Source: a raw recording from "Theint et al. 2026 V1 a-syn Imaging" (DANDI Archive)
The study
Lewy body dementias involve alpha-synuclein aggregates in cortical neurons and impaired visual perception. The authors injected primary visual cortex (V1) of Thy1-jRGECO1a mice with alpha-synuclein pre-formed fibrils, which seed aggregates, or a control solution, and imaged the awake mice through a cranial window over the following months, asking how the pathology affects spontaneous and visually evoked activity.

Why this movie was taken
It is one of many recordings in that series, not chosen for its content: upper-layer V1, awake head-fixed, 5 months after injection; fibrils or control is not stated. By protocol, gratings drifting in one of 8 directions were shown to the opposite eye for 1 s, with 3 s of gray between; onsets and directions are not in the file. Left: two-photon fluorescence of jRGECO1a, a red calcium indicator that brightens when neurons fire; it does not report aggregates. Right: same field, dF/F over each pixel's 30th percentile, black 0% to white +60%, smoothed, dim pixels damped; faint flickering grain is photon noise. Clip 0 to 59.6 s, 150 frames, each averaging 4 raw frames (10 Hz), so fast events are blurred. Pixels 1.1 µm. Rigidly aligned; depth motion and bleaching uncorrected. Possibly rotated or mirrored.

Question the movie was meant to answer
Which neurons and processes change fluorescence during grating presentation, if any, when, and by how much?

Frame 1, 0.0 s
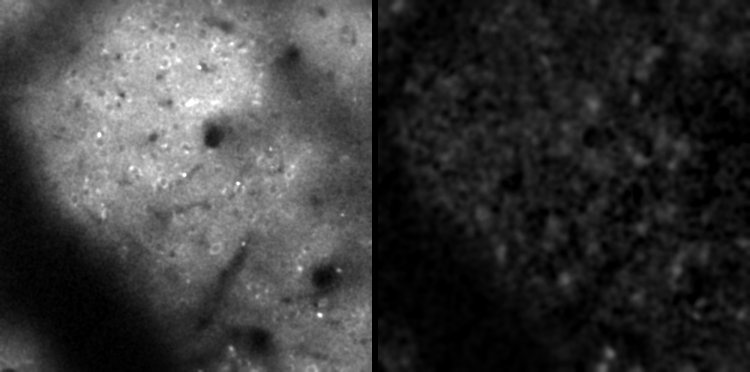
These are upper-layer neurons of mouse V1, embedded in a mesh of dendrites and axons that supplies most of the diffuse jRGECO1a glow. Some cell bodies appear as small rings because the indicator fills the cytoplasm and is largely kept out of the nucleus. The compact bright specks are harder to assign: jRGECO1a is known to accumulate in lysosomes [PMC4846379], so a steadily bright speck need not be an active cell. Blood vessels carry no indicator and show as dark discs and rods where they dive or run through the tissue. The broad dark band along one flank is probably the shadow of a large surface vessel.

When a neuron fires, calcium enters through voltage-gated channels and binds jRGECO1a, which brightens within tens of milliseconds. In V1 of Thy1-jRGECO1a mice the signal then halves within about 110-180 ms after a grating response [PMC6181368]. In healthy V1, many excitatory neurons prefer particular grating orientations or directions, so each stimulus should recruit a different sparse subset. The experiment asks whether seeded alpha-synuclein pathology alters such responses, but this animal's treatment is unknown.

At this moment the network looks quiet: dF/F shows only weak, scattered patches near the noise level, with no strongly active cell or synchronous neuropil rise. That fits a gap between responses, though stimulus timing is unavailable.

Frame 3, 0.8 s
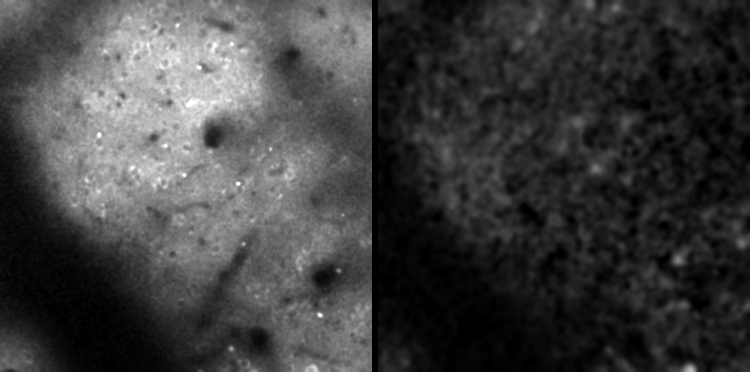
The network stays mostly quiet, with only a few candidate cells active and no strong shared response. A ring-shaped cell body at the lower edge of the field stands out by 0.8 s, both in raw fluorescence and in dF/F, and would fit calcium entering after a short burst of spikes. Meanwhile the small bright patch nearby at the start has dimmed. Two spots near the large vessel in that region are raised at both 0.4 and 0.8 s, so they are less likely to be photon noise.

The neuropil beside the dark flank also lifts slightly, by far less than the brightest spots. This could be weak shared input to many fine dendrites and axons, but several vessel profiles and small rings also change appearance, suggesting that the brain moved in depth. That motion could bring a new cell into focus or shift the background, so even the lower-edge cell's rise is tentative. Nothing here can be tied to a grating.

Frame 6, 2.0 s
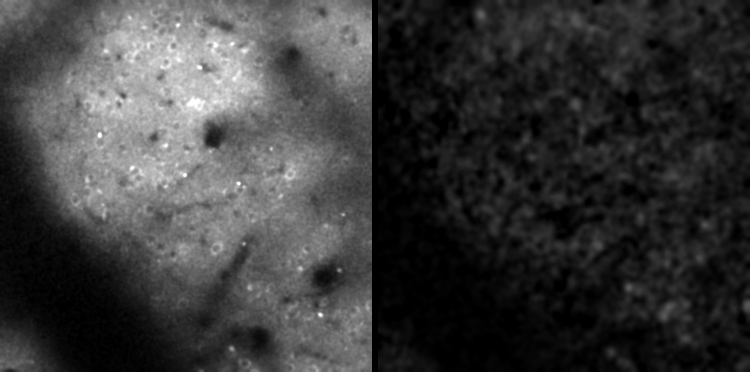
The neuropil brightens briefly and then falls back, but brain movement probably explains much of this. At 1.6 s, dF/F rises modestly across most of the field, including the island of tissue beyond the large vessel's shadow, with stronger patches along the dark flank and among the upper cell bodies. By 2.0 s it is as dark as or darker than at 0.8 s. Shared synaptic input could lift many dendrites and axons together, and jRGECO1a in these mice decays fast enough for a drop within 0.4 s. What input would not do is leave out one block of tissue: beyond the lower vessel the neuropil loses about 10% relative to the rest, with a sharp border along the vessel, as if the brain had tilted or shifted in depth.

The anatomy agrees: a cell-body ring above the oblique vessel becomes distinct at 1.6 s and stays visible at 2.0 s with little dF/F, while the thin vessel nearby loses contrast. The lower-edge cell has also faded, as a brief transient or a focus shift would allow. A small spot just below the central vessel climbs from 0.8 s to roughly 35% at 1.2 s, then fades by 2.0 s, as a short burst of firing would.

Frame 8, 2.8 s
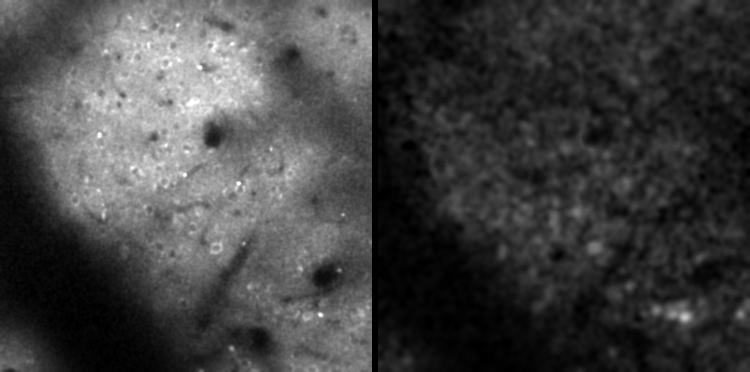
A sparse group of separate neurons probably fires around 2.4 s, the clearest activity so far, although focus change may contribute. Several cell-body rings brighten together, including the one above the oblique vessel, one nearer the dark flank and one below the central vessel. The strongest reach perhaps 40% dF/F or more, while the neuropil between them barely rises. By 2.8 s most have faded, but the ring above the oblique vessel keeps a weaker signal, as expected if calcium is being cleared and jRGECO1a is unbinding it.

A different cluster, close to rings and a bright speck below the lower vessel, is raised at 2.8 s, so it peaks later. The neuropil along the dark flank also lifts slightly.

Many rings look crisper at 2.4 s and blur at 2.8 s as the oblique vessel sharpens, so the tissue probably moved in depth again. The lingering ring is therefore the best candidate for real firing; the late cluster could be either. Sparse recruitment would suit a grating response, but spontaneous activity fits equally well.

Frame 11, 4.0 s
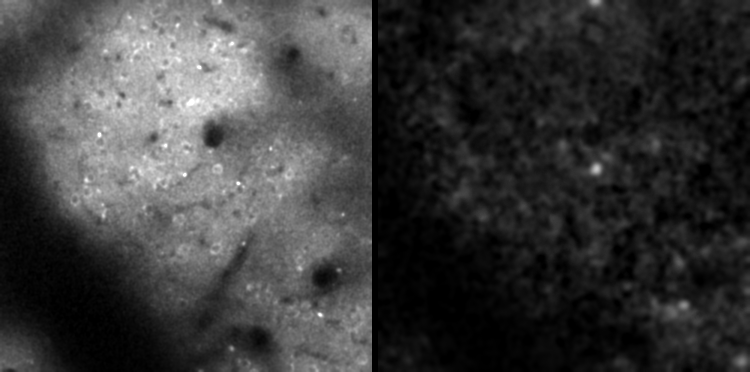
One neuron just below the central vessel probably begins a second and more sustained bout of firing while its neighbours quiet down; the spot that rose at 1.2 s lies in the same place. Its cell body is weakly raised at 3.2 s, brighter at 3.6 s and strongest at 4.0 s, at perhaps 40-50% dF/F, and it now stands out as a ring in raw fluorescence. A climb over about 0.8 s suggests repeated spikes adding calcium faster than the cell clears it, rather than one brief burst. The surrounding neuropil darkens by 4.0 s, so a shared background rise does not explain the signal, and nearby tissue shows no change in focus large enough to match it.

The brightest ring of the late cluster below the lower vessel falls from nearly 50% at 2.8 s to about 30% at 3.2 s and is close to its surroundings by 3.6 s. That pace fits jRGECO1a decay, so real firing in that cell is plausible. A neighbouring ring behaves separately, rising at 3.2 and again at 4.0 s; it was also raised at 1.2 s, so it could be another active cell or one moving in and out of focus. The ring above the oblique vessel weakens, lifts slightly at 3.6 s, then largely fades.

Such staggered single-cell activity does not reveal whether a grating was present.

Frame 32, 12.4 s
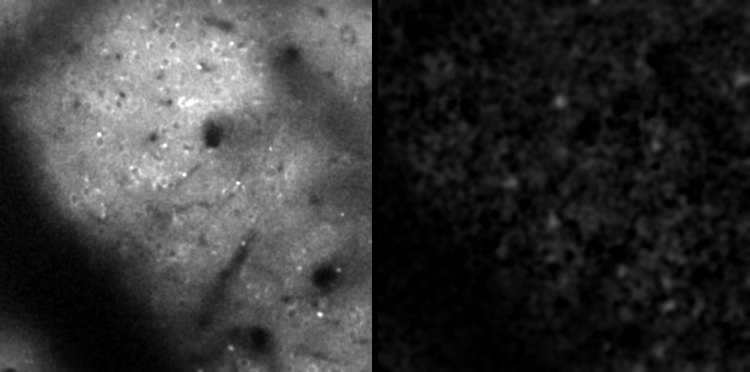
The network is quiet again at 12.4 s, but around 10 s it went through its broadest and longest shared rise so far, which firing explains better than movement. From 9.6 to 10.4 s the neuropil is about 10% above its preceding level across most of the tissue, and three compact sources rise well above it to roughly 40-50% or more: one near the upper vessel, a bent structure farther down and one just below the lower vessel. The neuropil lifts while the cell-body rings are still blurred; the rings become crisper only at 10.4 and 10.8 s, so refocusing follows the rise instead of starting it. The neuropil is back down at 10.8 s, as fast as jRGECO1a decay allows in these mice, while all three sources fade only partly; the one below the lower vessel persists past 11 s, so it probably keeps spiking. A grating response lasting about a second is possible, but unproven. A weaker rise came near 6 s.

The neuron below the central vessel had ended its bout by 5 s and is still at baseline. Two weak spots recur at 8.4, 12.0 and 12.4 s when the rings look blurred, and probably mark this shifted plane rather than new firing.

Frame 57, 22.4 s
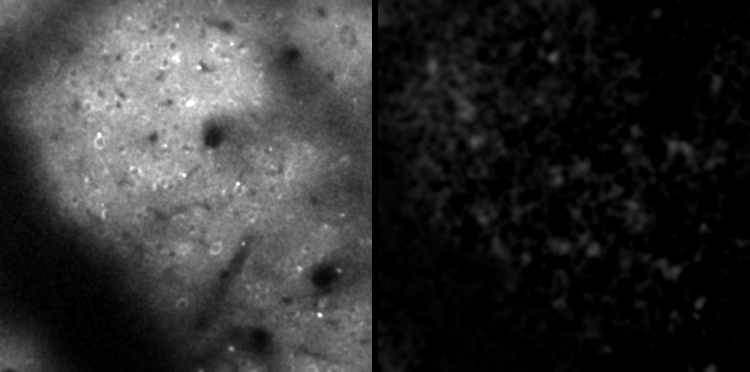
The network goes through four raised states about 4 s apart before settling at 22.4 s, and the first is the largest shared rise so far. From 13.6 to 14.4 s dendrites and axons brighten together across nearly the whole field, about 10% above their preceding level, while the rings stay blurred, so shared input explains it better than refocusing. The neuropil is down again by 14.8 s.

Movement then takes over. At 15.6-16.0 s many rings turn crisp and bright together while the tissue beyond the lower vessel darkens, and from 16.4 to 17.2 s the neuropil sits several percent low with the rings still sharp. A depth shift accounts for this patchwork better than firing.

Neuropil rises again at 17.6 s, and the neuron above the oblique vessel probably fires with it: its cell body reaches about 40% at 18.4 s and leaves a remnant at 18.8 s as the background falls. The neuropil then climbs unevenly from 20.0 to 22.0 s, when compact sources stand out beside the lower vessel and in the tissue beyond the central vessel, several of them persisting weakly at 22.4 s. Raised states near 10, 14, 18 and 22 s suit the 4 s stimulus cycle, but that is only a hint without onset times.

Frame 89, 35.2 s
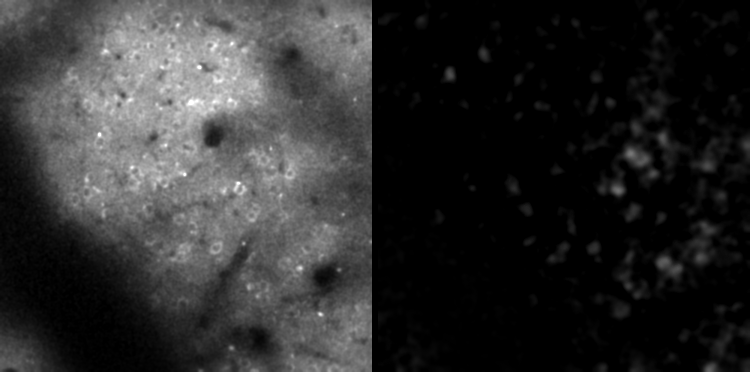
A broad neuropil rise has given way to a patchwork of brighter cell bodies at 35.2 s, probably because the brain shifted in depth after the response. Dendrites and axons brighten together across the field from 33.6 to 34.4 s, nearly 10% above their preceding level, while the rings remain blurred. By 34.8 s the neuropil has fallen below its earlier level, and at 34.8-35.2 s many rings sharpen, including rings near the dark flank with little dF/F. Calcium decay can account for the speed of the fall, but the dip below baseline and the clusters, perhaps 25-30% at their strongest, fit refocusing. Movement that trails a rise, as near 10 s, may be the animal's own reaction to the stimulus.

The clearest single-cell event comes earlier: the neuron above the oblique vessel starts to rise at 30.0 s, exceeds 50% at 30.4 s and fades through 30.8-31.2 s, well above a weakly raised neuropil. Its neighbours also sharpen then, but the cell is much brighter than at 35.2 s, when the focus is at least as crisp, so most of this is firing. It also rose at 22.8 s, when several rings came into focus together. An upper neuron peaks at about 30% at 31.2 s and is nearly lost by 31.6 s. A modest neuropil rise near 26 s, with this one, again suits a 4 s cycle.

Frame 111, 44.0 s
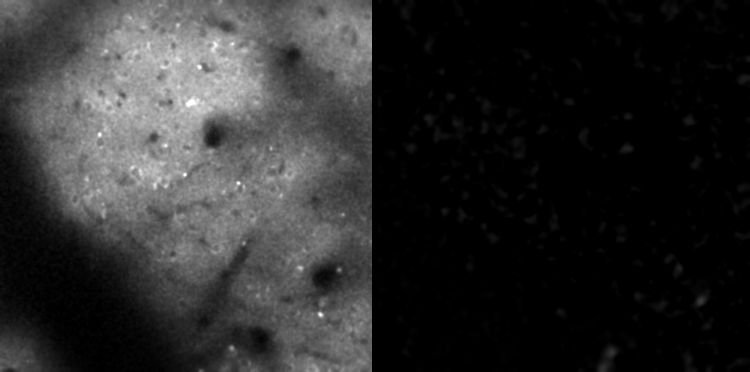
The V1 network is quiet again at 44.0 s, after a broad rise around 42 s that is a strong case for a real population response. Many cell-body rings stay recognisable from 40.0 to 40.8 s with almost no dF/F, then the neuropil lifts at 41.6 and 42.0 s with little obvious change in focus, so shared synaptic input and firing explain it better than movement. It subsides through 42.4 s and is gone by 42.8 s. The source just below the lower vessel reaches perhaps 50% or more and, like the one near the upper vessel, outlasts the neuropil peak, as decaying calcium would. The neuron above the oblique vessel rises only briefly.

These two sources and a bent structure closely match the set active near 10 s, and the first two were never so strong together in between. The 32 s interval equals eight 4 s trials, suggesting a repeated direction if their order was fixed, which is unknown. Earlier in the interval, at 36.0 s and off the 4 s rhythm, a neuron between the oblique vessel and the dark flank reached about 50% during a one-frame neuropil rise, probably spontaneous firing or movement. Blurred rings at 44.0 s show that depth has since shifted.

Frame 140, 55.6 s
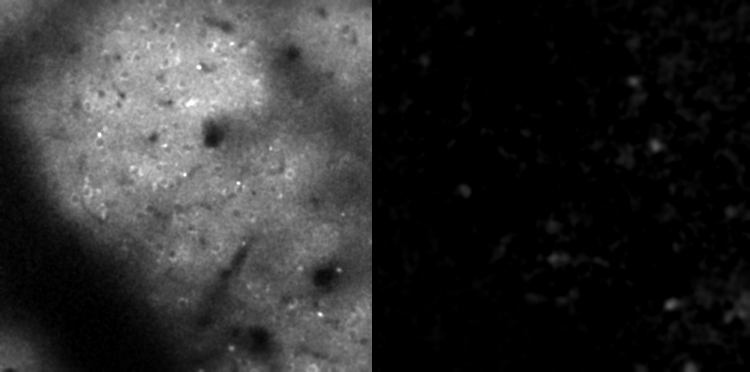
V1 again passes through brief, widespread active states, and their timing strengthens the case for a stimulus-locked response. The neuropil jumps at 49.6 s and again at 53.6 s; separate cell bodies and processes stand out at 54.0 and 54.4 s near the dark flank, beyond the central vessel and around the lower vessel. By 54.8 s the neuropil is down, at a pace jRGECO1a decay allows. Rings are no crisper at 53.6 s than just before and sharpen only afterwards, so focus does not start the rise. Neuropil jumps at 9.6, 13.6, 17.6, 33.6, 41.6, 49.6 and 53.6 s are all separated by multiples of 4 s. Gratings may trigger only some large rises, or arousal may gate them; onset times are still missing.

The largest change is a loss: from 48.4 to 49.2 s the whole tissue dims by about 10% in proportion to its brightness, while many rings become crisper and a few brighten. That fits a temporary depth shift better than silenced firing, and it exaggerates the rebound at 49.6 s. Near 46 s there is no sharp shared rise, although a neuron below the lower vessel stays raised by roughly 30-50% from 44.4 to 45.6 s, probably firing on its own.

A compact source beyond the central vessel, one of the weak spots seen near 8 and 12 s, peaks above 40% at 52.0 s, vanishes at 54.0-54.8 s as rings sharpen, and returns at 55.2 s. Repeated refocusing probably explains much of this.

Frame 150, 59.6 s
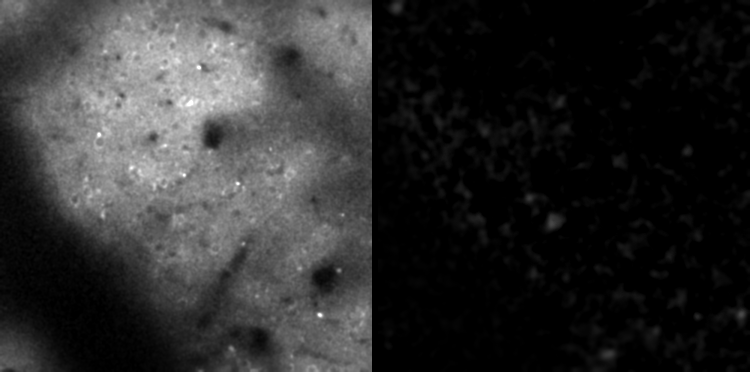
V1 passes through one last widespread active state and is quiet again by the end. The neuropil begins to lift at 56.8 s, is raised across nearly the whole field at 57.6 s, and subsides by 58.4 s, when a few sources outlast it: a cell body between the central vessel and dark flank, also bright in raw fluorescence, and an elongated cluster beyond the central vessel, the bent structure seen near 10 and 42 s. This rise follows the previous one by 4 s, strengthening the case for grating-locked input.

The near-total darkening at 58.8 s is within reach of jRGECO1a decay in these mice, although the neuropil ends slightly below its level before the rise, so a small movement may add to it. Stray screen light is unlikely to matter: across the 4 s cycle the shadowed flank gains only in proportion to its own faint fluorescence, whereas added light would lift it as much as the bright tissue. By 59.6 s many rings have blurred.

The compact source beyond the central vessel peaks again near 56.4 s, before the neuropil, then is lost in it. Refocusing or independent firing remains possible. Without onset times, neither a cell's preferred direction nor a pathological effect can be inferred.

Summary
In V1, visual input and local firing let calcium into cell bodies, dendrites and axons, where it brightens jRGECO1a. This network moved between quiet and briefly active states locked to a 4 s rhythm. Neuropil jumps near 10, 14, 18, 34, 42, 50 and 54 s, more gradually near 58 s, and weakly in most other cycles; near 46 s no sharp rise is detectable. The jumps start at the same phase of the cycle, last about 1.2 s and fall as fast as jRGECO1a decays in Thy1 mice, whose signal halves within 110-180 ms [PMC6181368]. The pattern of responding sources also repeats after 32 s, or eight trials, which indicates tuned neurons and a fixed order of directions. Depth movement is real but mostly separate: rings usually sharpen after the neuropil rises, and movement dominates at 1.6, 15.6-17.2 and 48.0-49.2 s, when whole blocks of tissue brighten or dim. Movement also tends to follow the cycle, so the 4 s rhythm alone would not exclude it. The level between events falls by about 6-7% through the clip, probably through bleaching, which would make late rises look smaller.

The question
Largely answered, except for directions. Neuropil and a sparse set of cell bodies very probably respond to gratings. The best frames are 9.6-10.4, 13.6-14.4, 33.6-34.0, 41.6-42.0, 53.6-54.4 and 57.6 s; 44.0 and 59.6 s show quiet periods. Neuropil rises about 5-11% above its preceding level in clear cycles and about 4% in weak ones; compact sources reach about 30-50% or more. The sources below the lower vessel and near the upper vessel respond strongly together only near 10 and 42 s, as tuned cells would. The bent structure beyond the central vessel responds in most cycles. The neuron above the oblique vessel also rises in most cycles, by very different amounts, but about half of its variation follows focus; its 30.4 s peak is the clearest. The neuron below the central vessel fires off the rhythm, near 1.2 and 4.0 s. Two other grating recordings in the series share both the 4 s and the 32 s rhythm, and two more show the 4 s rhythm without a clear 32 s repeat; a spontaneous recording shows neither. Without onset times I cannot measure latency or name preferred directions. Motion and bleaching make amplitudes approximate; stray screen light contributes little. A treatment effect cannot be judged.

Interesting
1. The bent structure beyond the central vessel rises at least 5% above its surrounding neuropil in 12 of 15 cycles, whereas many neurons do not. It is probably a broadly tuned pyramidal cell or several overlapping cells and processes; an interneuron is less likely, because Thy1-jRGECO1a is expressed mainly in pyramidal neurons [PMC6181368]. Recurrence is fairly certain, although focus contributes; identity is not. Outline its parts separately and compare responses across directions.

2. Spatial response patterns eight trials apart match about twice as well as other pairs, and still do after focus changes are discounted. A fixed order of eight directions and tuned ensembles explain this. Trials four apart match slightly better than most other lags, as opposite directions of one orientation would. Confidence is high for the 32 s repeat and low for the four-trial hint. Stimulus logs and more repeats would test it.

3. Response size varies, and extra rises occur off the rhythm. Those near 15.6 and 48 s come with refocusing and are probably movement; at 36 s one neuron rises to about 50%, so firing is more plausible. Arousal or running could scale responses and move the brain together: running is known to increase V1 pyramidal responses [PMC5030095]. Confidence is low. Record pupil and running, and add a calcium-insensitive fluorophore to measure motion.

